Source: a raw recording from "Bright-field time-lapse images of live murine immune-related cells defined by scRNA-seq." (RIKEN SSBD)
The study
Single live mouse cells were filmed in bright field, then isolated by an automated cell picker and profiled by single-cell RNA sequencing, which gave each cell its type. One set covers three cell lines (T cell, leukemia, hematopoietic progenitor); the other covers primary peripheral blood mononuclear cells (CD4+ T, CD8+ T and B cells).

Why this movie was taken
It is one recording of many, made to pair label-free images of a living cell with its sequenced identity; it was not chosen for any event and may be uneventful. It shows one primary B cell. No treatment, stimulus or control is recorded; medium, temperature and substrate are unknown. Single greyscale panel, one focal plane, Nikon Ti2-E inverted microscope, 20x objective. Brightness is optical contrast and depends on focus, not a reporter. 30 frames, 1 min apart, 0 to 29 min. The field is a 32 x 32 µm crop, enlarged 4x (bicubic) to 0.08 µm per pixel, with fixed contrast and no frames dropped or averaged. The crop appears re-centred on the cell in each frame (inferred), so travel cannot be measured. Any other cell in view is of unknown type.

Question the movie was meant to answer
What do this B cell's outline, size and internal texture look like over 29 min, and do they change?

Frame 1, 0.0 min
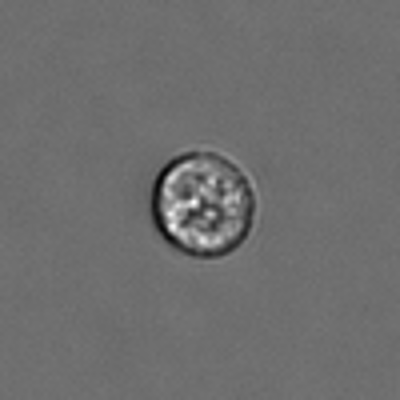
This primary mouse B cell was identified by its transcriptome after filming. A circulating B cell is mostly nucleus, with a thin cytoplasmic shell holding a few mitochondria, a small Golgi and the centrosome. From other work, resting B cells keep their chromatin condensed and their metabolism low, while a thin actin cortex under a microvillus-bearing membrane holds them round. Chemokine or adhesion cues can polarise that cortex into a leading edge and uropod, and antigen binding to the B cell receptor can drive spreading and, over many hours, growth. No such cue is recorded here, so the movie tests how stable an apparently unstimulated cell's shape, size and texture are over half an hour.

At the start the cell is rounded and unpolarised: its outline is smooth and nearly circular, about 8 µm across, with no lamellipodium, uropod or bleb, as expected of a cortex under even tension and little adhesion. That size fits a small lymphocyte, and the sharp, continuous border suggests an intact membrane. The coarse mottling inside probably combines clumped chromatin with organelles above and below the nucleus; without a label, and with contrast that depends on focus, I cannot assign individual spots or trace the nuclear envelope.

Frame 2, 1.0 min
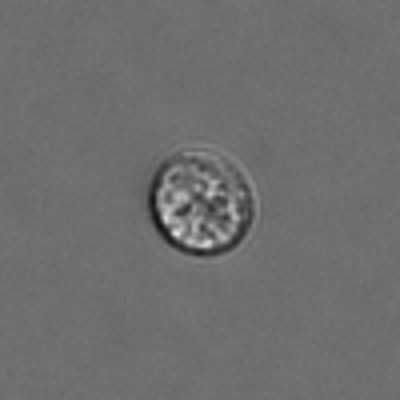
The B cell stays rounded and its outline barely changes. Along one side the dark border fades, leaving a paler, smoother crescent between the granular interior and a thin pale outer line. The cell is no longer or wider than a minute ago (long axis still about 8.6 µm), which argues against a cortical bulge or a new leading edge. The border was already heavier on the opposite side at the start, so a small tilt or focus change that costs this flank its edge contrast is the simplest reading. A nucleus shifted off-centre, leaving a wider band of organelle-poor cytoplasm, remains possible, but a single frame does not establish polarity.

The internal mottling is also rearranged, with few spots matching those of a minute ago. Condensed chromatin rarely remodels on that scale in a minute, so a weakly attached cell rolling or its nucleus turning, together with organelle movement and refocusing, is more likely than a change in nuclear state. Nothing here suggests growth or activation.

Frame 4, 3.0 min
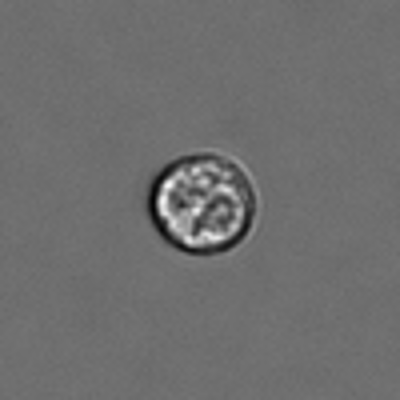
The B cell keeps its even, unpolarised round shape. The pale crescent of 1 min has gone by 2 min and does not return by 3 min: a dark border again runs almost all the way round, and the cell is about 8.3 µm across, as before. Edge contrast that comes back with no change in width argues against an established leading edge and fits a cell rocking slightly or moving slightly through focus. A somewhat broader, greyer rim remains on the same flank, so a slightly off-centre nucleus is still possible.

The interior is finely mottled at 2 min, but by 3 min it shows a few coarser dark domains separated by bright bands, one of them bounded by an arc. Turned by about 30°, this pattern resembles the one at the start, so some of the same contents have probably come back into view after the cell or its nucleus turned. The dark domains may be chromatin-rich parts of the nucleus or a nuclear fold. A one-minute switch is too quick to suggest chromatin decondensation or activation.

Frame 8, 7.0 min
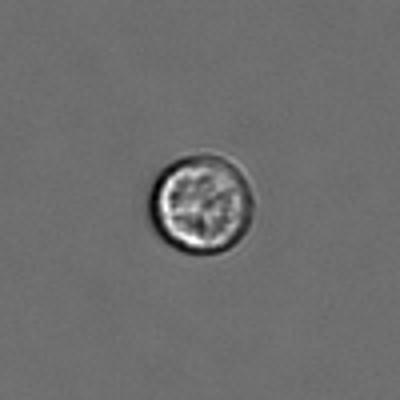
The B cell holds its resting form while its contents turn as a unit. By 7 min it is again smooth, nearly circular and about 8.2 µm across, with no sustained protrusion, spreading or growth. Its border briefly becomes slightly angular at 4 min and shows a shallow notch at 6 min. Each is clear in only one frame, so these could be small cortical fluctuations or changes in tilt and focus, not a developing polarity.

The dark domains and bright bands of 3 min can be followed through 7 min while they turn by about 35° in the plane of view, mostly between 4 and 5 min and with small swings to and fro after that. A layout that survives while it turns points to rotation of lasting structures, perhaps the clumped heterochromatin typical of mouse nuclei and the organelles around it, and not to chromatin remodelling. The heaviest part of the border does not turn with the contents, so it is probably an optical effect of tilt or uneven illumination. A smooth outline carries no landmark, so it remains open whether the whole cell turns on a weak contact or only the contents turn inside a still cortex.

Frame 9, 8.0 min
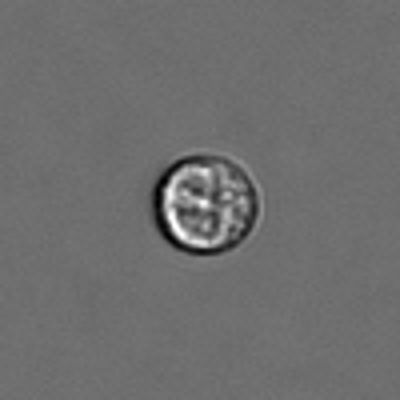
The B cell now shows what looks like its basic layout from the side: a large eccentric nucleus with most of the organelles gathered beside it. A rounded domain about 5 by 6.5 µm, holding dark patches around a bright centre, lies against one flank. A crescent up to about 2 µm wide, full of small spots, fills the other. The spots are probably mitochondria and vesicles; in resting lymphocytes actin around the centrosome helps tether it to the nucleus (PMC8873515), and the Golgi and other organelles commonly gather there. The bright arc that edges the domain lies just inside the border that has been heaviest since the start, so much of it may be refraction at the cell edge and not the nuclear envelope.

A finely spotted sector lay about 60° round the cell at 3 min, and the central pattern has turned by about 60° since then. The crescent is therefore probably the same organelle pole carried round beside the nucleus, not organelles gathering within a minute, though focus may sharpen it. The outline stays smooth, round and about 8.3 µm across, so this internal asymmetry comes without a leading edge or uropod.

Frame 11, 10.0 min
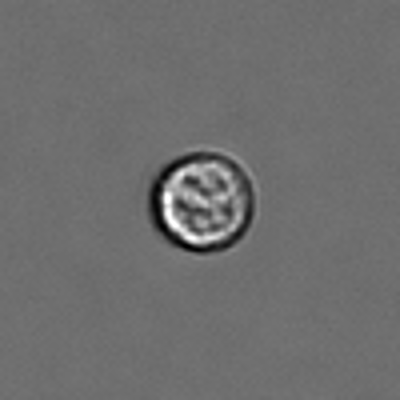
The B cell's contents hold almost the same orientation for two minutes while the organelle crescent fades from view. A bright band between dark patches persists from 8 to 10 min, swinging only about 10 to 15° to and fro in the plane of view. Had the organelle pole rolled above or below the nucleus, this central pattern should have changed with it, so a large roll is unlikely. The lasting band supports a stable nuclear pattern, perhaps clumped chromatin.

The spotted crescent is narrower and less distinct at 9 min, and by 10 min only a thin grey rim remains on that flank, beside coarse dark patches that fill a nearly round interior about 6.5 µm across. Over the same minutes the border becomes the heaviest so far and the texture the coarsest, so a shift of focus has probably hidden the small organelles; they need not have dispersed. The heavy border also limits how much of the interior can be seen, so the wider interior is not evidence of nuclear swelling. The cell remains smooth and about 8.2 µm across, with no sign of polarisation or growth.

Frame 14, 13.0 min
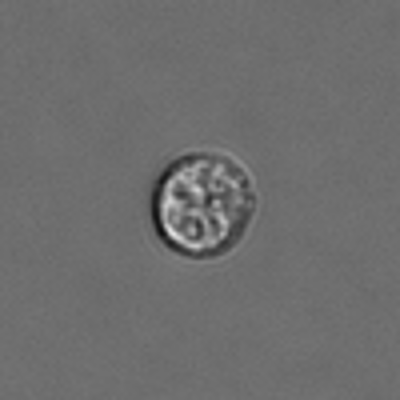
The B cell's contents turn by about 60° within one minute, the fastest rotation so far. The bright band between dark streaks still points much as before at 11 min. At 12 min the same pattern has swung round as a steep bright wedge beside a dark streak, in the same direction as the slower net turn since 3 min; together they make about 125° in nine minutes. The layout survives the turn, so it is probably a lasting nuclear feature such as clumped chromatin or a fold. The outline gives no landmark to show whether the cell or only its contents turned. Loose contact with the substrate or microtubule motors acting on the nucleus could drive it; neither is reported here.

At 13 min the pattern can no longer be followed with confidence. Small spots reach the membrane on the flank that kept the grey rim at 10 min, next to a smoother grey wedge of probable cytoplasm. The spotted edge forms a blunt corner with a flattened stretch beside it, perhaps a slight cortical bulge, but one frame does not establish polarity. The border is also much thinner and greyer, so refocusing contributes; the apparent diameter of about 8.4 µm is not evidence of growth.

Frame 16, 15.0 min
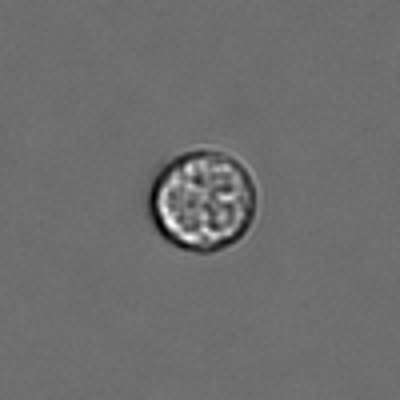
The B cell rounds off again, so the blunt corner at 13 min was not an emerging leading edge or uropod. By 14 min that flank curves smoothly and the spotted edge and grey wedge have shrunk. By 15 min a darker border encloses the whole cell, about 8.4 µm across. The spots and wedge lay where the border has usually been thinnest and faded as it darkened, so refocusing can account for their loss; a roll of the organelle pole is possible but not required.

Inside, a bright diagonal band at 14 min runs from a gap in the bright inner rim toward the opposite side. At 15 min a similar gap, with a small dark spot in it, lies roughly an eighth of a turn around the cell, with a shorter bright band leading inward. These could be one nuclear cleft carried round by rotation, but the other mottling matches too weakly to confirm it. The membrane forms a slight point over the gap, perhaps a small cortical bulge; a single frame cannot establish protrusion.

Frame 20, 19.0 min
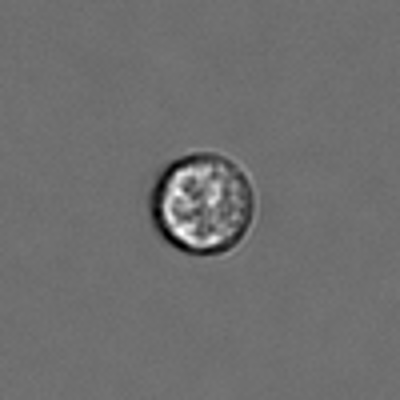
The B cell keeps its resting shape while its contents turn again. Between 16 and 18 min the interior pattern swings by about 45° in the plane of view, in the same direction as the turn of 3 to 12 min, and the zones near the centre and near the edge turn together. That fits a round, weakly attached cell turning in place, or a nucleus turning with the organelles around it. By 19 min, when coarse patches fill one side and fine spots the other, the pattern is too altered to follow firmly.

Single features are less reliable than the pattern as a whole. A dark spot ringed by a bright line at 16 min, perhaps a vesicle or a chromatin clump, is no longer distinct at 17 min, and the possible cleft of 14 to 15 min cannot be traced onward. The spots at 19 min lie on the flank where the border is usually thinnest, so focus may be revealing them and they need not mark a pole turning into side view.

The slight point at 15 min is gone by 16 min, and a shallow flattening of the nearby border at 17 min does not last either, so neither grew into a protrusion. At 19 min the cell is smooth, nearly circular and a little over 8 µm across.

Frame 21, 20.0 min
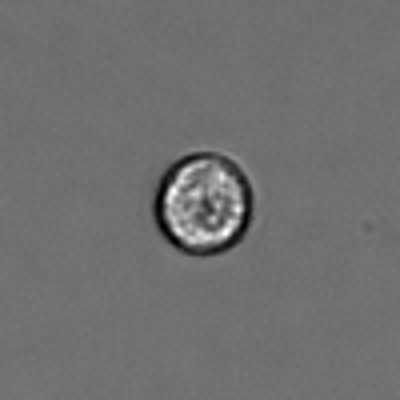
The B cell becomes nearly symmetrical in appearance, most likely because the focal plane has shifted and not because its organelles have moved. At 19 min small spots reached a thin, greyer border on one flank while the opposite border stayed heavy; at 20 min the border is the heaviest so far, and it and the bright zone inside it run almost all the way round. The heavier side has stayed in nearly the same place even while the contents turned by more than 100°, so the two flanks start with unequal contrast for optical reasons, and a change of focus can alter one more visibly than the other. A small roll or tilt cannot be excluded.

A dark, comma-shaped patch now lies near the centre, perhaps clumped chromatin or a nuclear fold, but it has no clear counterpart a minute earlier. The cell looks slightly oval, about 7.9 by 8.3 µm, within earlier frame-to-frame variation. With no protrusion, spreading or growth, it still looks like a resting lymphocyte.

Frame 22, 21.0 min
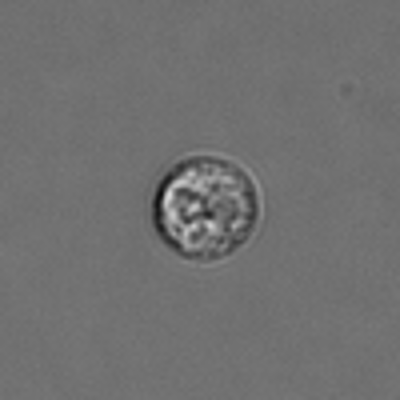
The B cell shows no clear change of its own; the near-uniform heavy border of 20 min becomes thin and one-sided in a minute, most likely because the focal plane has shifted relative to the cell. The border stays heavy and lined by a bright zone on the flank where it has been heaviest for most of the movie, but thins and greys around most of the rest, where small dark spots now reach the membrane. These spots may be mitochondria or vesicles near the cortex that the heavy border had hidden. A slight rocking could add to this but is not needed to explain it.

Inside, a dark spot near the centre may be the comma-shaped patch of 20 min, now joined to a dark loop around a bright core. Beside it lies a smoother grey area. The rest of the pattern does not match the previous minute at any rotation, so the loop could be clumped heterochromatin at a nuclear fold or clustered organelles; it is too new to suggest remodelling. The cell is smooth, unpolarised and about 8.3 by 8.4 µm; the rounder, slightly wider outline is within earlier variation and not evidence of swelling or spreading.

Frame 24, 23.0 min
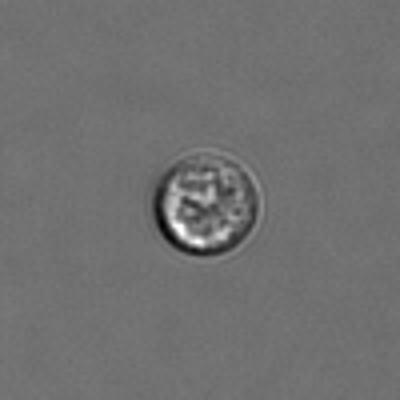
The B cell keeps its round resting form, and its apparent internal polarity is doubtful. At 22 and 23 min a bright arc curves around one side of a rounded, dark-patched domain about 5 µm wide, which could be the nucleus. The far flank holds small spots, perhaps mitochondria or vesicles, behind a thin, greyer border. This resembles the layout at 8 min, but the arc lies just inside the heaviest border, on the flank that has carried both for most of the recording while the contents turned. Persistence of the arc for two frames is therefore expected from edge refraction and does not by itself show an off-centre nucleus or a roll.

The dark loop of 21 min is lost in finer mottling at 22 min, and the oblique dark streak beside a bright wedge at 23 min cannot be matched to it. That loop is therefore poor evidence for a fixed nuclear fold. The cortex still holds the cell smooth and nearly circular, about 8.3 µm across, without protrusion or growth.

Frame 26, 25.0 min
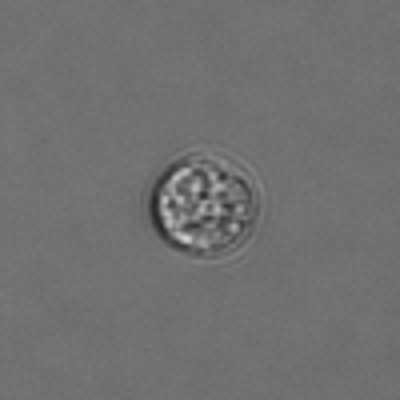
The B cell stays round and resting while its interior turns finely granular, probably because a different optical section through it has come into focus. At 24 min the border thins and small dark spots appear on the flank that carried the bright arc, as well as opposite it, so organelles probably surround or overlie much of the nucleus; some spots could be chromatin clumps. The arc fades with the border and partly returns at 25 min on the same side where the border is heavy, as expected if it is mostly refraction at the cell edge.

A smoother grey patch, about 2 to 3 µm wide, lies near the opposite flank in both frames and gains a thin dark outer arc by 25 min. It could be organelle-poor cytoplasm or part of the nucleus. The pale rim outside it may be thin cytoplasm or diffraction, not an established protrusion. The true edge is hard to place: the dark border measures about 8 µm across and the pale rim nearly 9 µm, so these frames give no evidence of growth or spreading.

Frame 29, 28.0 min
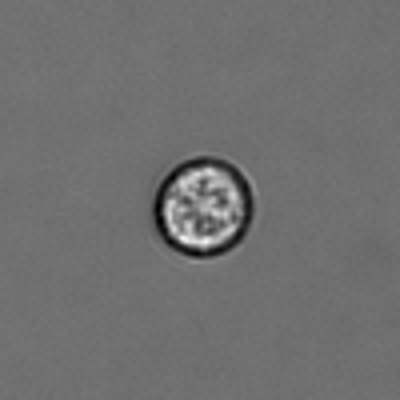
The B cell stays rounded and resting, and the marginal flank of 25 min does not become a protrusion. At 26 min that flank holds smooth pale bands between thin dark lines, perhaps thin cytoplasm or diffraction at the cell edge. At 27 min spots and a slightly uneven border replace them, and by 28 min an even, circular border closes over the site. A brief cortical ripple is possible.

The 28 min border is the heaviest and most uniform so far. The cell now looks about 8 µm across, against roughly 8.4 µm at 27 min, but views with the heaviest borders, as at 10 and 20 min, have also looked the smallest and then reversed, so a focal shift is likelier than shrinkage. No blebs suggest apoptosis.

Dark patches surround a brighter centre, as at 5 to 8 min. The pattern itself does not match those frames at any rotation, however, and the bright centre is strongest here where the border is heaviest, so lensing by a round, defocused cell probably contributes more than recurring heterochromatin.

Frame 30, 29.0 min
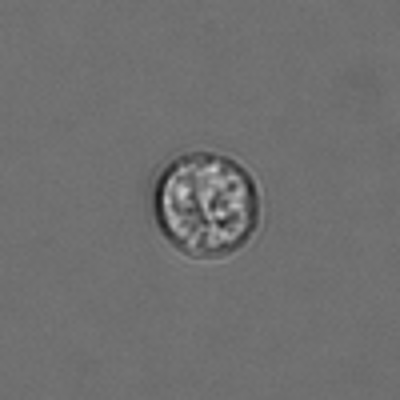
The B cell ends the recording as it began, rounded and apparently resting. In the last minute the heavy border thins and greys, most clearly at two opposite stretches, and the outline widens from about 8 to 8.3 by 8.6 µm. This reverses the apparent narrowing at 28 min, supporting a focal shift over a real volume change. One greyer stretch is slightly flattened, but a single frame does not establish cortical activity.

The bright-centred pattern gives way to an oblique dark streak beside a bright wedge, with dark patches on either side. Similar-looking pairs appeared at 12 and 23 min, but the surrounding patterns do not match at any rotation, so this is probably chance overlap of chromatin and organelles and not one fold returning to view.

Over 29 min the cell shows no sustained polarisation, spreading, growth or blebbing. Its contents turned as a unit between 3 and 12 min and again between 16 and 18 min, while much of the later change in texture followed focus. Whether the whole cell or only its contents turned remains open, and resting state remains an inference from shape.

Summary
A B cell in this state is mostly nucleus, with a thin shell of cytoplasm and a few organelles. From other work, a tensioned actin cortex keeps such cells round until chemokine, adhesion or antigen cues polarise or spread them. This cell stayed round, mostly 8.0 to 8.5 µm in mean diameter, from 0 to 29 min. Small outline irregularities at 4, 6, 13, 15 and 17 min did not last, so none became an established leading edge or uropod.

The contents were not still. From 3 to 12 min a recognisable pattern of dark patches and bright bands turned by about 125° in the plane of view, with small reversals and a swing of about 60° between 11 and 12 min. It turned again by about 45° from 16 to 18 min. The layout survived these turns, so this was rotation and not chromatin remodelling. After 20 min large focus changes hid any rotation. The heaviest border and brightest arc stayed on nearly the same flank for most of the recording while the contents turned, so they reflect fixed tilt or uneven illumination and not cell polarity. Resting state remains an inference from shape.

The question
The movie answers the question for outline and size. The outline is smooth and nearly circular, without sustained protrusion, spreading or blebbing (0, 8, 15, 23 and 29 min). Size shows no trend: apparent diameter varied by a few tenths of a micrometre, the heaviest-bordered views looked smallest (10, 20 and 28 min), and the narrowing at 28 min reversed by 29 min, so focus is the likeliest cause. Growth of less than about 0.2 µm cannot be excluded.

Texture changes have at least two sources. One is rotation of lasting contents (3 to 12 and 16 to 18 min). The other is focus, which makes the interior coarse when the border is heavy (10 and 28 min) and fine when it is thin (25 min). Without labels or focal stacks, independent organelle movement cannot be separated from these.

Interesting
1. The contents turn inside an outline that shows no change. This could be the whole cell turning on a weak contact, or the nucleus turning inside a still cortex. Confidence is high for the rotation from 3 to 12 min, moderate for 16 to 18 min, low for the cause. Test with a surface-bound bead and a DNA dye, which would separate whole-cell from nuclear rotation, and with microtubule depolymerisation.

2. The spotted crescent at 8 min appears to have been carried round with the nuclear pattern from its place at 3 min. An organelle pole tied to the nucleus would explain this: in resting lymphocytes actin around the centrosome helps anchor it to the nucleus, and the anchor is released when B cells meet antigen (PMC8873515). Confidence is moderate for the shared turn, low for the organelles' identity. The spotted flank at 23 min is poor evidence for the same pole. Test with centrosome, Golgi and mitochondrial labels.

3. This cell made no clear protrusion, whereas two other B cells filmed in the same set pushed out brief thin processes. It may have been less adhesive or in a different state. Confidence is high for the difference, low for the reason. Test by comparing adhesion and motility genes in the cells' sequenced profiles.

